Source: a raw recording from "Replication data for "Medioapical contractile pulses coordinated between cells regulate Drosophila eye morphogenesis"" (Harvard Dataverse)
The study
The authors film the apical surface of the retina in living, intact Drosophila pupae, through the opened pupal case, while the lattice of cells around the ommatidia remodels. They examine actomyosin and Rho1 activity at the middle of the apical face (medioapical) and at junctions. Each ommatidium has four central cone cells and two primary pigment cells, framed by secondary (edge) and tertiary (corner) lattice cells and bristles.

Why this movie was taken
It is one of several recordings of eyes overexpressing Rho1, reportedly induced transiently with GAL4/GAL80ts; induction time and pupal age are not in the file (the paper's measurements are at 28 h after puparium formation). Grey is AniRBD-GFP, the Rho-binding domain of Anillin, a sensor of active Rho1. Single panel, 63x confocal, 0.086 µm per pixel, 172 frames about 7.2 s apart, about 20.7 min. No stimulus during recording is listed. One plane per time point, probably a projection of a thin apical z-stack. The brightest signal is clipped; straight black borders are probably from drift correction; brightness can change with bleaching or focus. The deposit has no unperturbed control for this sensor.

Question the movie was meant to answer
Where is the active-Rho1 sensor found in the retinal cells when Rho1 is overexpressed, and does its distribution change over time?

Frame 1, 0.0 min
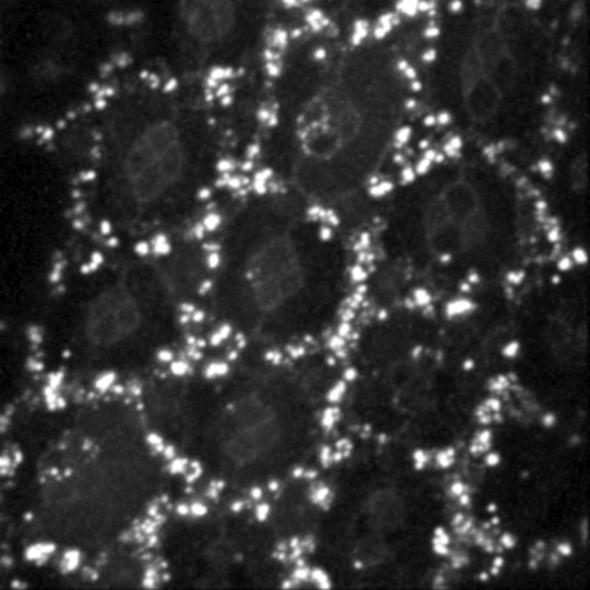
The pupal retina is an epithelium of repeating ommatidia: four cone cells sit at the centre of each, two primary pigment cells enclose them, and a shared lattice of secondary and tertiary cells and bristles separates neighbours. These cells hold and adjust their apical shapes with actomyosin. Rho1-GTP drives it by activating formins, which build actin, and Rho-kinase, which activates myosin II; in other epithelia this activity often comes in medioapical or junctional pulses. AniRBD-GFP binds Rho1-GTP, so it should gather where Rho1 is active. The movie asks where that is when Rho1 is in excess, and whether it changes.

At the start, the sensor is strikingly concentrated in the lattice: clustered, often clipped puncta, a few ring-like, encircle most ommatidia. Cone cells carry only a weak haze with faint junctional outlines, and most primary cells are dark, their shared junctions barely visible. Two ommatidia differ, with hazier primary cells and puncta around or over the cone cells, perhaps reflecting uneven expression.

The puncta do not form continuous junctional belts or a smooth medioapical web. They could be active Rho1 clusters, vesicles carrying Rho1 and sensor, or sensor aggregates; one frame, without a control, cannot distinguish these. Their movement and lifetime should help.

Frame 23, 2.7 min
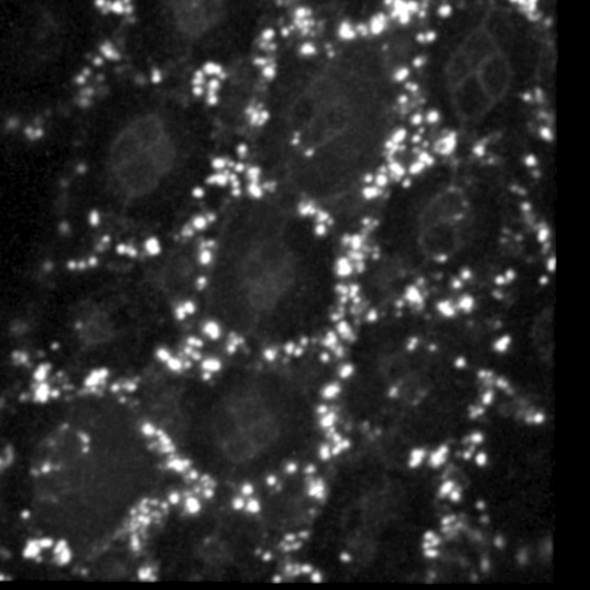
Individual cone cells appear to contract while the lattice keeps its sensor in long-lived bodies. In the right-hand ommatidium, the upper cone cell starts as a dark-centred outline. From about 0.7 min puncta appear inside it and along its contacts, and by 2.4 min its outline has shrunk from roughly 7 to 5 µm² as its sensor brightened. In the upper ommatidium, the puncta around the cone cells draw together until about 1 min, then thin by 1.7 min to a few spots along their lower edge that persist. Rho1-GTP recruiting myosin II would explain a shrinking apex that gains sensor, and cone-cell shapes in the pupal eye are known to depend mostly on contractile forces [PMC5443664]. Myosin is not imaged, so membrane compartments moving through the plane remain possible.

Most lattice clusters stay recognisable for the whole 2.7 minutes, with only local regrouping: one elongated cluster below the right-hand ommatidium separates into two between 0.8 and 1.3 min. Medial myosin pulses in the amnioserosa recur every 1.5 to 6 min [PMC4656187], so this persistence favours durable bodies but does not yet exclude pulsing. The lattice frame shows no obvious contraction.

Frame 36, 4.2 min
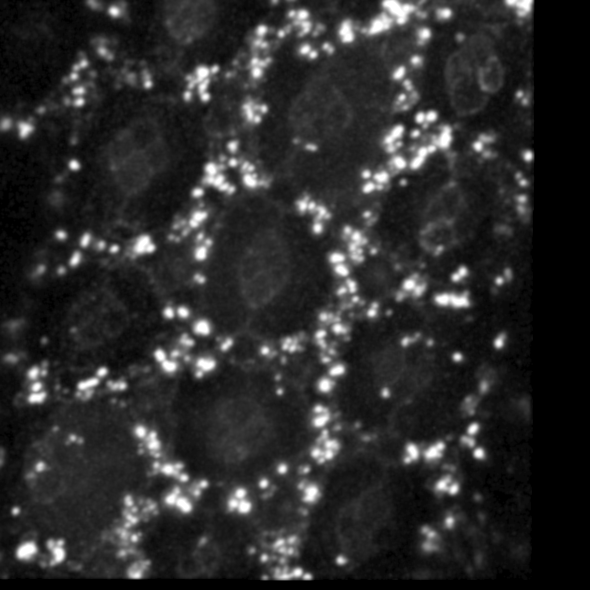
Two cone cells constrict their apices one at a time, gaining sensor as they shrink. In the upper-right ommatidium, the right-hand cone cell keeps a thin ring of about 7 µm² until 2.9 min; the ring then tightens to about 4 µm² by 4.1 min, roughly doubles in brightness, and fills with small puncta. Its lower neighbour keeps its size meanwhile, which a shift of focal plane across the group would not readily produce. In the right-hand ommatidium, the puncta near the upper cone cell's contact fade as the lower cone cell starts to shrink and brighten from about 3.4 min. Active Rho1 driving junctional and medioapical myosin II is the likeliest cause, although myosin is not imaged.

The lattice's clusters behave like discrete bodies that jostle and regroup. Below the right-hand ommatidium, the two that had separated close up again into one bar by about 3.8 min. One side branch of the lattice fades and blurs from about 3.1 min, probably partly by leaving the focal plane, so I would not read it as Rho1 inactivation. The lattice frame still shows no clear contraction.

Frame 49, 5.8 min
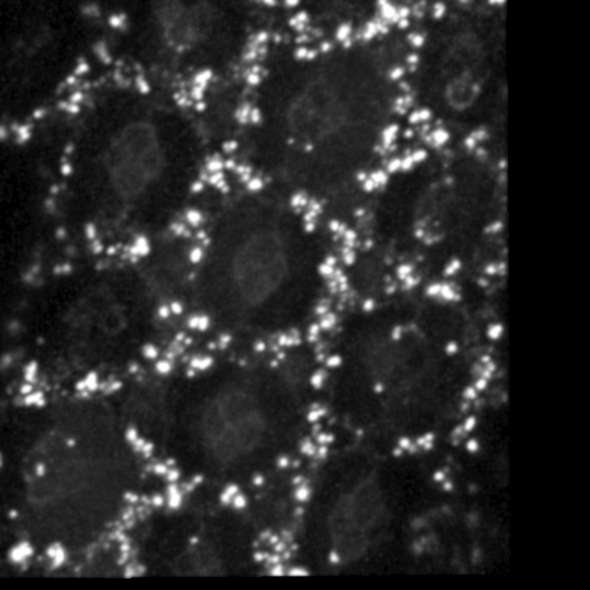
The constriction passes from one cone cell to its neighbour, so Rho1 is probably activated cell by cell rather than across the whole cone group. In the upper-right ommatidium, the right-hand cell loses its distinct ring by about 4.8 min. The lower cell, which already had a faint, wide outline, now tightens from about 7 µm² at 4.4 min to 4 µm² at 5.8 min. Its edge brightens and sensor also rises in its centre while the ring is still wide, so both junctional and medioapical Rho1 may be involved. In the right-hand ommatidium, the lower cone cell shrinks to about 4 µm² by 4.8 min, and its bright ring breaks into puncta from 5.3 min, with one large punctum at its lower-left edge by 5.6 min. Contracting cortex gathering into clusters would produce this; membrane breaking into vesicles is the main alternative.

The lattice holds its clusters without obvious contraction. Beside the next ommatidium down, a hazy stretch resolves in place into bright puncta by 5.3 min while clusters further down blur, which probably reflects focus. Within that ommatidium, isolated puncta and a short arc persist, so not all signal inside the ommatidia is short-lived.

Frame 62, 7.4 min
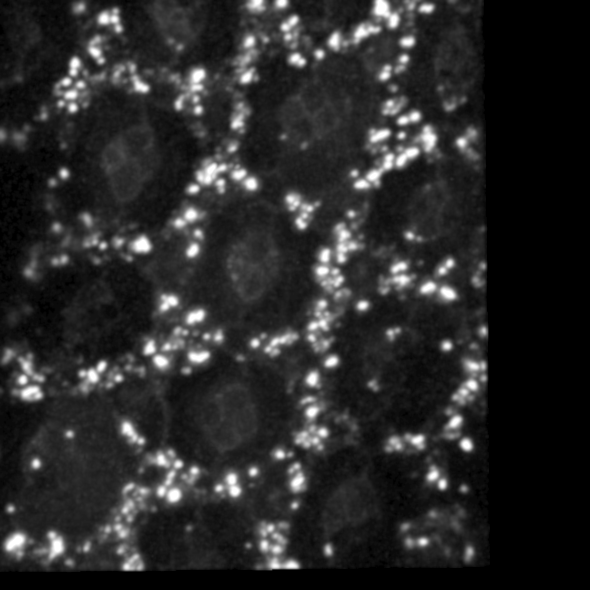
The contracted cone cells now lose their rings and leave compact bodies behind. In the upper-right ommatidium, the small lower cell keeps its ring until about 6.5 min; by 7.4 min only a few puncta remain along its lower edge. In the ommatidium below, the broken ring gathers into a bright punctum with a curved tail. The tail fades, but the punctum stays bright to 7.4 min, so what is lost is the cortical ring and not the body it fed. In the left-hand ommatidium, a small ring at the edge of the cone group brightens at about 6.3 min and is mostly gone by 6.8 min. Active Rho1 dwindling after each contraction would clear the ring, and the lasting puncta could be endocytosed membrane, clustered cortex or sensor aggregates. Focus contributes elsewhere, because cone-cell contacts sharpen in the upper-left ommatidium meanwhile.

The short arc in the next ommatidium down loses its tail from about 7.1 min, leaving puncta. In the lattice, the bar that closed at 3.8 min separates again by about 6.9 min, both halves still bright. Such parting and rejoining favours mobile bodies over Rho1 pulses. The lattice shows no clear contraction.

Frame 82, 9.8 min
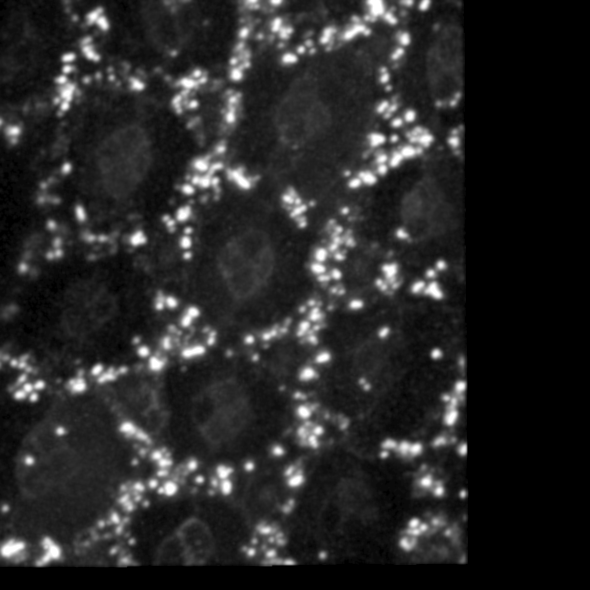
A cone cell in the bottom ommatidium outlines itself and then begins to load with sensor. This group, nearly featureless at 7.4 min, shows a wide, thin ring by 8.2 to 8.6 min. The ring reaches about 8 µm² at 9.3 min; by 9.8 min its edge is brighter, its centre holds about twice the earlier signal, and it has started to narrow. Rho1 activation at the junctions and across the apical face would fit. The cone group to its right loses definition meanwhile, so a tilted surface crossing the plane could account for the outline's first appearance, though less well for its loading.

Not all cone-region signal is fleeting. In the lower-right ommatidium, two small groups of puncta persist throughout, and the one left from the fading arc tightens from a doublet to a single spot by about 9.2 min, as drifting vesicles or aggregates might.

In the lattice, the bar below the right-hand ommatidium rejoins by 7.7 min and parts again near 8.6 min. Further down, a hazy patch resolves within about a minute into a lasting ring of bright puncta, perhaps outlining one cell or bristle group, though focus may contribute. No lattice contraction is evident.

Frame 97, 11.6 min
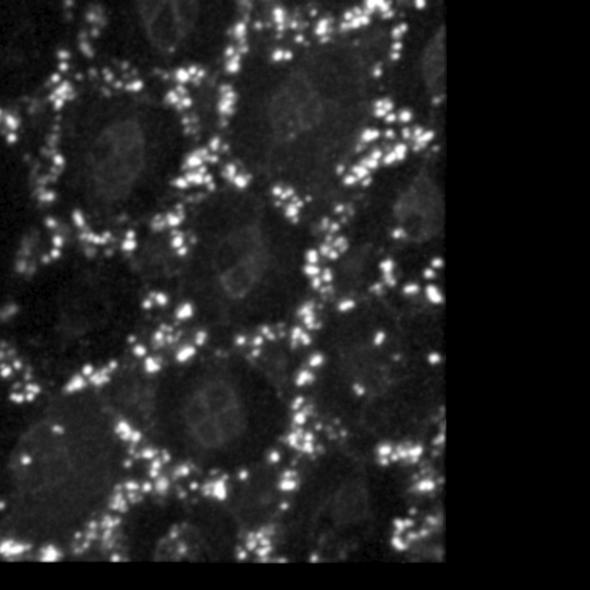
Two cone-region rings contract and collapse into puncta. In the bottom ommatidium, the ringed cone cell narrows from about 7 to 4 µm² between 9.8 and 10.8 min as its edge brightens and beads, and by 11.6 min mostly bright puncta remain. In the lower-right ommatidium, no ring is visible at 10.4 min beside its long-lived puncta; a small ring is present at 10.7, clearest at 11.0, reduced to an arc at 11.3, and gathered into a punctum by about 11.5 min. The neighbouring puncta stay sharp throughout, so broad defocus is unlikely. A burst of active Rho1 that contracts a small apical domain would fit both. A membrane compartment crossing the plane remains possible, especially for the small ring, whose cell I cannot identify.

Elsewhere, four cone cells and their cross-shaped contacts emerge from haze in the lower-centre ommatidium. The top ommatidium's contacts also sharpen as the left-hand group fades, so tilt or focus still competes there.

The lattice keeps its clusters, with local regrouping and no clear contraction, so its bodies outlast the cone-cell rings.

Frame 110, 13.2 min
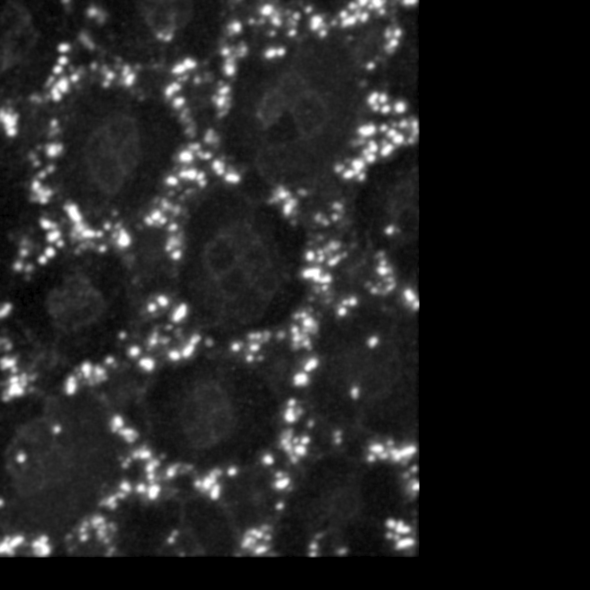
Some cone cells now open apices that carry little sensor, the opposite of the contractions seen earlier. In the upper ommatidium, the whole cone group is hazy until 12.1 min; then the lower cone cell turns dark within a frame or two, with a faintly outlined neighbour beside it. The dark apex covers roughly 3 µm² from 12.3 to 13.1 min. The upper-left cell stays diffusely filled, at about the brightness it had before, so the contrast comes from sensor leaving its neighbour more than from new medioapical activity. In the central ommatidium, the lower cell's outline gives way to cross-shaped contacts at 12.3 min, then to a small ring around a dark upper-left cell within a wider, faint group. Low Rho1 activity would let such apices relax and widen. The abrupt onset could also be cone-cell apices sitting at different depths in the imaged slice.

The left-hand cone group emerges as those at the right edge and lower centre lose definition, so focus still competes there. The lattice keeps its clusters without clear contraction, and the two isolated puncta in the lower-right ommatidium persist.

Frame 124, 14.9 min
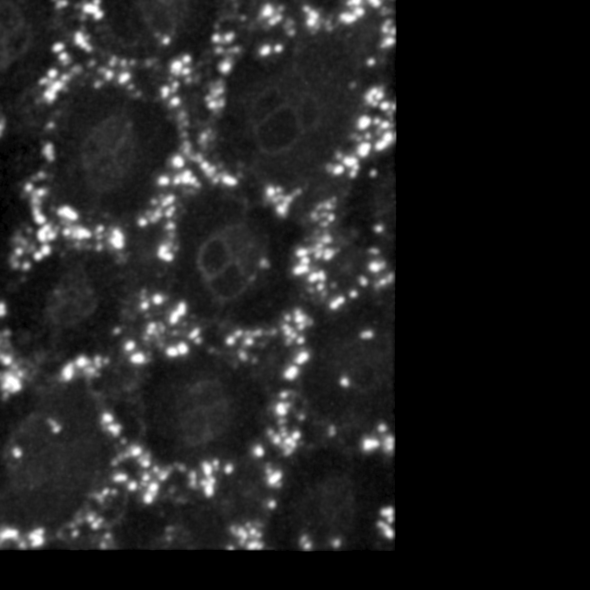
The cone cells that had gone dark keep widening and become thinly outlined, as if relaxing. In the upper ommatidium, the dark lower cell's sensor-poor area grows from roughly 3 to 6 µm² between 13.1 and 14.9 min, and from 14.3 min a thin ring of about 11 µm² encloses it, while the haze in its neighbours fades. In the central ommatidium, the small ring of the upper-left cell strengthens from 14.0 min, its lower neighbour gains one, and a punctum appears at the group's right-hand corner from 13.8 min. Low medioapical Rho1 with a remaining junctional pool would give open, outlined apices. A plane passing from a domed cap down to the junctions would also replace haze with rings, though one cell's steady widening fits relaxation better.

The left-hand ommatidium does the reverse: one small cone cell fills with sensor at 13.6 to 14.0 min, then shrinks to a punctum by 14.6 min, like a brief medioapical pulse.

The lattice keeps its clusters without clear contraction. Above the lower-centre ommatidium, two bodies join at about 13.4 min and break apart again at about 14.5 min, and the isolated puncta of the lower-right ommatidium persist, favouring durable, mobile structures.

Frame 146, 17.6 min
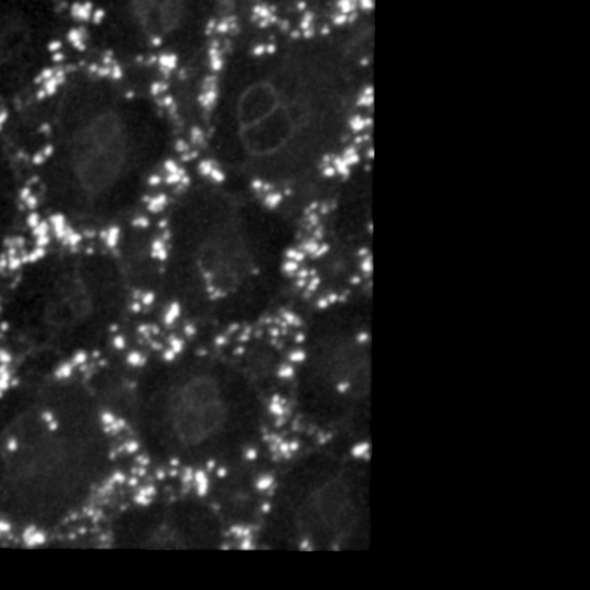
The cone cells of the central ommatidium contract in turn, the upper-left first and the lower with it or just after. The upper-left cell's ring tightens from about 6 µm² at 14.9 min to 4.5 at 15.5 and 3 at 16.5 min, brightening until about 16 min, and loses its distinct outline by 16.7 min. The lower cell's edge beads from about 15.9 min, leaving a row of puncta along the group's lower-left edge that persists to 17.6 min. Active Rho1 recruiting myosin II could shrink these apices and gather their cortex into clusters. A plane rising through a domed apex would also narrow a ring, but explains the brightening and the leftover puncta less easily. Cone cells in the ommatidia nearer the right edge did the same between about 3 and 7 min, so this is a shared behaviour.

In the upper ommatidium, two cone cells meanwhile stay wide and sharpen their outlines and shared contact, one at nearly 12 µm² until 16.7 min, while a third, beside them, fades. Neighbouring groups are thus out of step.

The lattice keeps its clusters; one chain at the upper junction compacts into a short bar, without clear frame contraction.

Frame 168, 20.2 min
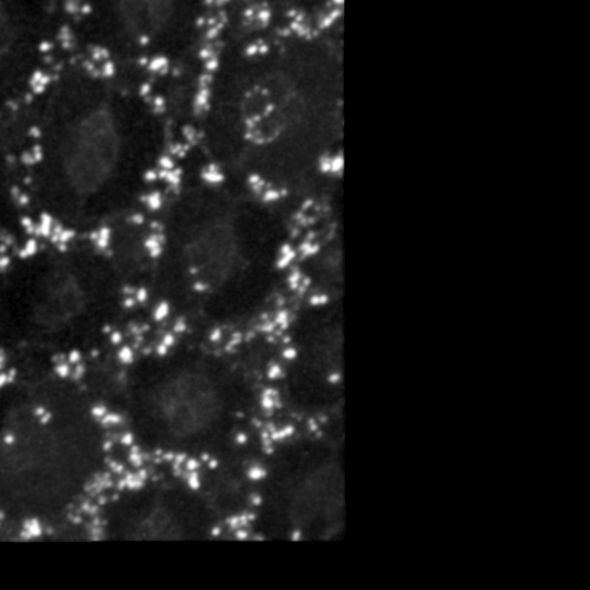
The two wide cone cells of the upper ommatidium now contract together, following the same ring-to-puncta course as the earlier cone cells. The lower one narrows from about 10.5 µm² at 17.6 min to 8 at 19.1 min. The upper one goes from about 7 at 18.2 to 4.5 at 19.1 min, and sensor rises at its centre as well as its edge while the ring is still wide, so medioapical Rho1 probably joins the junctional pool. Their rings turn beaded by 18.9 min; by 19.4 to 20.2 min mainly puncta remain, tracing a smaller version of the outline and brightest along its lower-left edge. The group's bright signal climbs more than tenfold to about 19.7 min while the lattice stays sharp, so focus alone explains it poorly. Active Rho1 recruiting myosin II, with the cortex gathering into clusters, fits best; membrane breaking into vesicles could add to the puncta.

In the central ommatidium, the leftover puncta merge by about 18.2 min into two small groups that remain at 20.2 min, with one more at the right-hand corner fading at the end. The lattice's clusters might form similarly, but here they merely regroup and persist, without clear frame contraction.

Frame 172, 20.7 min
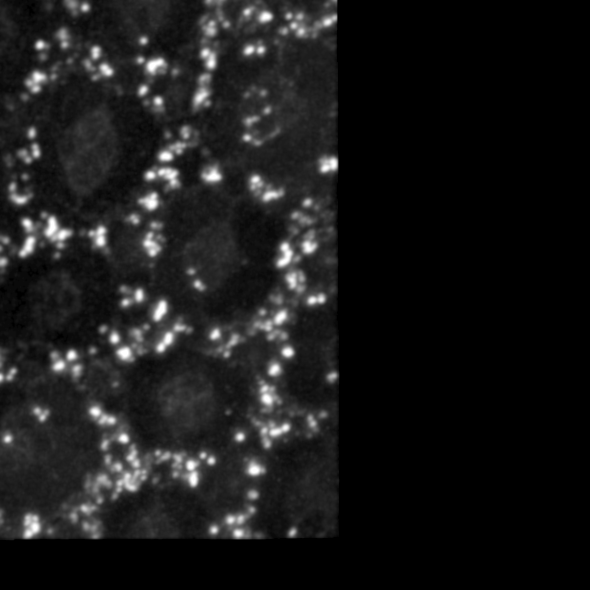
The contraction in the upper ommatidium has passed its peak, and its remnants are condensing and fading. Bright signal in the cone group falls about a fifth from its maximum near 19.7 min; the puncta thin out mostly along the upper and right-hand parts of the outline, while the lower-left ones last longest in roughly the same places. Active Rho1 could be decaying there as cortical clusters disassemble, or vesicles could be leaving the plane. In the central ommatidium, two small groups persist. Fainter cone-cell contacts elsewhere vary from frame to frame, too briefly to read as Rho1 switching.

The lattice keeps its clusters to the end, and its frame has changed area by only a few percent over the whole movie. With Rho1 in excess, then, the sensor occupies two populations: durable, mobile lattice bodies, possibly aggregates or vesicles, and cone-cell apices that widen with little sensor, then shrink as it rises, break into puncta and fade within minutes. The second behaves like pulsed Rho1 activity. Without a control or membrane and myosin markers, neither the puncta's identity nor dependence on overexpression is settled.

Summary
The retinal lattice and cone cells should shape their apices through Rho1-GTP, which promotes actin assembly and activates myosin II. Throughout, the lattice carries most sensor in bright clusters that jostle, part and rejoin (one bar repeatedly, 0.8 to 8.6 min), while the lattice frame changes area by only a few percent.

Cone cells change faster, cell by cell and out of step with neighbouring ommatidia. A wide, dark-centred apex with a thin ring shrinks, typically by about a third to a half over 1 to 3 min, as sensor rises at its edge and centre; the ring then beads and collapses to puncta. I could follow this in eight cone cells of five ommatidia: near the right edge at 0.7 to 7 min, at the bottom at 9 to 11.6 min, centrally at 14.9 to 17 min, and in the upper ommatidium at 17.6 to 20 min. The reverse, a dark apex widening, precedes the last one (12.3 to 15.5 min). Local actomyosin contraction is the likeliest cause, since a neighbour can keep its size while one cell shrinks. Focus and tilt probably explain many fainter changes.

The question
Partly answered. The sensor is mainly in lattice puncta throughout (0.0 to 20.7 min), with weaker cone-cell haze, outlines and puncta, and mostly dim primary cells. The authors report that this sensor forms aggregates in lattice cells when Rho1 is overexpressed, and the durable, mobile clusters fit that. Distribution changes over minutes in cone cells: compare the rings at 14.9 min with the puncta at 20.7 min. Cone rings suggest junctional Rho1 activity, and the rise at the centre of contracting cells (for example at 5.3, 9.8 and 18.2 min) suggests a medioapical pool too, although one projected plane separates them imperfectly. The lattice puncta cannot be assigned to either pool. Without a control or membrane and myosin markers, the movie cannot show that the puncta are active Rho1 or that overexpression caused them.

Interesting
1. Cone-cell contractions may leave durable bodies. In the right-hand ommatidium, a ring that contracts at 3.4 to 5 min leaves a punctum still bright at 14.9 min; the central ring leaves two groups. In the lower-left ommatidium, puncta coalesce into two spots by 5.8 min, and one resolves into several again from about 15 min. Coalescing cortex, endocytosed membrane or aggregation could do this. Confidence is good for the sequence, low for mechanism. Image membrane and endosome markers, and block endocytosis.

2. Cone cells may cycle slowly. The upper ommatidium is in the beaded stage at 0.5 to 1 min and again near 19.6 min, with a dark, widening apex between. In another Rho1-overexpressing eye from the same dataset, one cone cell contracts at about 2 to 3.5 min, reopens, and contracts again at 19 to 21 min. Amnioserosa myosin pulses are faster, 1.5 to 6 min [PMC4656187]. Confidence is moderate that it recurs, low for a period. Record longer, with full z-stacks and myosin, in eyes with normal Rho1.

3. The primary-cell regions of the upper and lower-left ommatidia stay hazier than most others. Uneven sensor or Rho1 expression could explain this. I am fairly sure of the difference, unsure of the cause. Co-image tagged Rho1 and a control sensor that cannot bind Rho.

